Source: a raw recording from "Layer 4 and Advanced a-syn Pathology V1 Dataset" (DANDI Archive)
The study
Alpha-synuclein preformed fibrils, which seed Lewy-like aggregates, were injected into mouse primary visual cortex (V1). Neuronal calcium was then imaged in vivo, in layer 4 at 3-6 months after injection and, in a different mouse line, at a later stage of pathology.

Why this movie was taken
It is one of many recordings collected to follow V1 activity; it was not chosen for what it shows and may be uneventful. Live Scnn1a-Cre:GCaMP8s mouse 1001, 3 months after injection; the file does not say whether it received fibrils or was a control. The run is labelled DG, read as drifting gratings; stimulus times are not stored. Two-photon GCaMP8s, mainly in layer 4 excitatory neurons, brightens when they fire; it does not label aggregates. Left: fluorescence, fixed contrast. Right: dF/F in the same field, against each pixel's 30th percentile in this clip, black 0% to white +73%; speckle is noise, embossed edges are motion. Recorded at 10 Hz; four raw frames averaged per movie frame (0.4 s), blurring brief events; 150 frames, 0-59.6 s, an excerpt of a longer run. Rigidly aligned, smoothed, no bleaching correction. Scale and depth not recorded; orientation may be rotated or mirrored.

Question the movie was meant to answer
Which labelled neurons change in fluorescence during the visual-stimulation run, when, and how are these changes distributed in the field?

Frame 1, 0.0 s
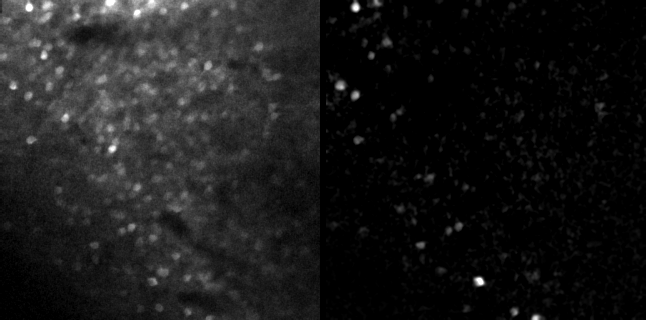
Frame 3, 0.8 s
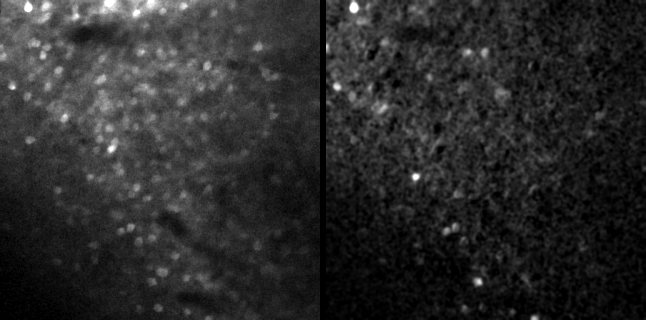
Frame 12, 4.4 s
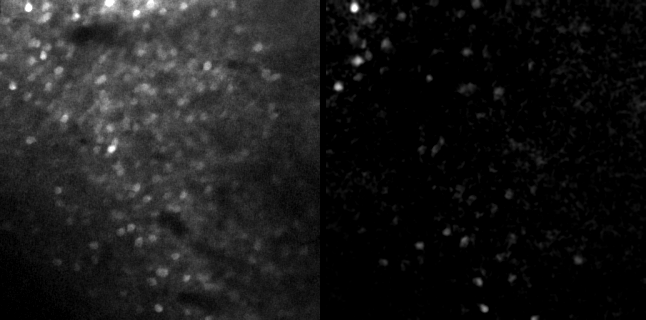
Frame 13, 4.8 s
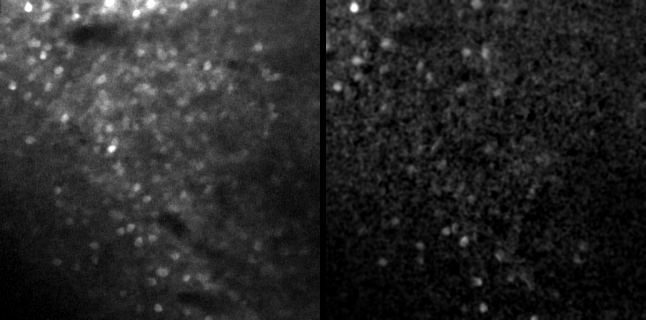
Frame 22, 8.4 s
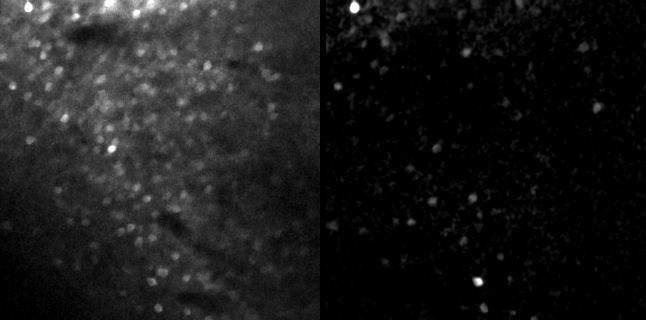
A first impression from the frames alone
A lower-field neuron returns near multiples of 4 s, with several rises about 12 s apart. At what looks like the same position, one lower-left soma stands out at about 0.0, 11.6, 15.2-15.6, (faintly) 19.6, 23.6, 27.2-28.8, 35.6, 47.2-47.6 and 59.2-59.6 s. Most of these share nearly one phase of a 4 s cycle, and 11.6, 23.6, 35.6, 47.6 and 59.6 s are 12 s apart. The soma beside the lower vessels is also raised near 0.0, 3.2, 7.6-8.0, 11.2-11.6, 19.2-20.4 and 23.6 s. A bottom-edge soma appears near 19.6, 23.6, 44.0 and 51.2-52.8 s. The summary found no clear locking of somatic onsets to the 4 s background rhythm, but pooling cells could hide a small locked subset. Layer 4 neurons driven by gratings should respond at stimulus onsets, so these would be the best candidates for visually driven cells (inference). The times were read by eye from unevenly spaced frames, so chance matches are a real risk.

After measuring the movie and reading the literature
Neurons fire in step with a 4-second cycle
Three neurons in the lower part of this mouse visual cortex field brighten on almost every 4-second cycle, as expected if a repeating visual stimulus drives them, and they belong to a minority that peaks about 1.3 seconds after most other rhythmic cells.

What cannot be tested comes first: stimulus times are not stored, so a visual cause is inferred, and treatment is unknown.

The first reader suspected that a lower-left neuron returned at multiples of 4 s and feared chance. It is not chance. The soma is one clear cell at the cited frames and its trace barely changes when surrounding signal is subtracted. A peak search with no assumed period finds 13 peaks in each of the 3 named cells, with 4 s phase concentration 0.91-0.99. They are the 3 most strongly 4 s-modulated of 133 segmented cells. Nor is this a small hidden subset: 55 of 133 cells carry the line, against about 5 at other frequencies.

The likely cause is a repeating visual trial. The line is in 5 of 5 grating movies from 3 mice, and at background in the 1 spontaneous movie. In time since recording start the 5 mean phases agree (p 0.0013; p 0.008 counting each mouse once), and agree less without the offset correction. That points to a trial started with the recording. Against a clean control, the spontaneous movie has its own 0.26-0.27 Hz peak in 34-36 of 154 cells, unexplained.

The 12 s claim fails as a rhythm: rises come on almost every cycle, three-cycle grouping gives p 0.09, and pooled lag-12 s p is 0.70, although lag 12 s is raised in two of the named cells and in this movie's late group. All 3 cells correlate better at 32 s, which would fit eight directions in fixed order; only 1 of 5 movies shows this alone, and it was post hoc.

Pooling did hide something. Rhythmic cells fall into two phases: 38 ramp late in the cycle and 18, including the 3 named, peak sharply about 1.3 s afterwards. The late group is in 4 of 5 grating movies, where 55 of 63 cells labelled late on the first part of a clip stayed late; in the fifth, 0 of 9 did. Its size depends on background subtraction (12 to 20 cells here). Spatial grouping is significant in 2 of 4 movies, both from one mouse, and its direction differs between fields. I infer stimulus-on and stimulus-off responders, without knowing which is which.

Grating-driven layer 4 neurons are well known (PMC7092962). The record reports no such analysis and no source paper was found. The value is practical: the missing trial period and its phase are recovered. Full 10 Hz runs with stimulus logs would settle onset versus offset.

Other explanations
1. Chance from reading times by eye: about 1%. All 150 frames and a prominence search agree for 3 of 3 cells.
2. Tissue motion or neuropil bleed-through: about 3% for the named cells. Shift has no strong 4 s line. Against my reading: neuropil is itself 4 s modulated, and late-group size depends on subtraction: 12, 18 and 20 cells at coefficients 0, 0.7 and 1.0 here, and 4 versus 11 in rec_16238715.
3. Stimulus light reaching the detector: about 3% as sole cause. It could add to the background but does not give compact somata with different phases.
4. Intrinsic rhythm or arousal: about 5%. For: the spontaneous movie has an unexplained 0.265 Hz line in 34 of 154 cells with phase R 0.84. Against: DG phases agree in recording time.
5. True 12 s periodicity: about 5%. The late-group lag-12 s excess in this movie may be two preferred directions three steps apart (inference).
6. Processing: rigid alignment, smoothing and per-pixel baseline cannot make a rhythm whose phase follows recording start across different clip offsets. Four-frame averaging (0.4 s) blurs onsets and could alias a faster oscillation, but a fast grating component would not obviously give one peak per 4 s; 10 Hz data would settle it. The 60 s excerpt gives only 15 cycles and fewer than two 32 s repeats, so the 32 s result is fragile.
7. A synuclein effect: untestable, treatment unknown.

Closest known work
Nearest: PMC7092962 (opened at passages). Two-photon imaging of drifting gratings in mouse V1; around 90% of layer 4 cells respond. Same: many layer 4 cells driven by gratings. Differs: OGB-1, 6.5 s gratings with 13 s blanks, averages over stimulus frames; no phase groups in the passages read. What is left as new is only the recovered 4 s trial phase for this dataset and the early/late split.
PMC6971207 (opened at passages): Scnn1a-Cre layer 4 endoscope imaging; tuning with eight directions, 3 s gratings, 5 s grey. Differs: stimulus-selective plasticity, GCaMP6f; no early/late map in passages read.
PMC4537103 (opened at passages): early plus delayed orientation-selective V1 responses to grating flashes. Differs: layer 2/3, brief flashes.
PMC10409754 (opened at passages): edge-induced tuning in superior colliculus; only a lead for spatial grouping.
PMC8643497 (opened at passages): cortical calcium imaging after striatal synuclein seeding; stimulus words matched references only.

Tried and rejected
12 s periodicity by cycle grouping and lag correlation: not supported overall. Cycle-by-cycle population correlation with one common window: no clear sequence, except lag 8 p 0.035 in rec_16238715; replaced by windows set to each cell's phase. Long fold periods were not used because they contain the 4 s component; the shortest test periods had empty bins, so 'best period 2.4' there is meaningless. Field matching within mouse 1001 gave only weak peaks at large shifts, so cells were not matched. Full-run 10 Hz data and stimulus times were not available.

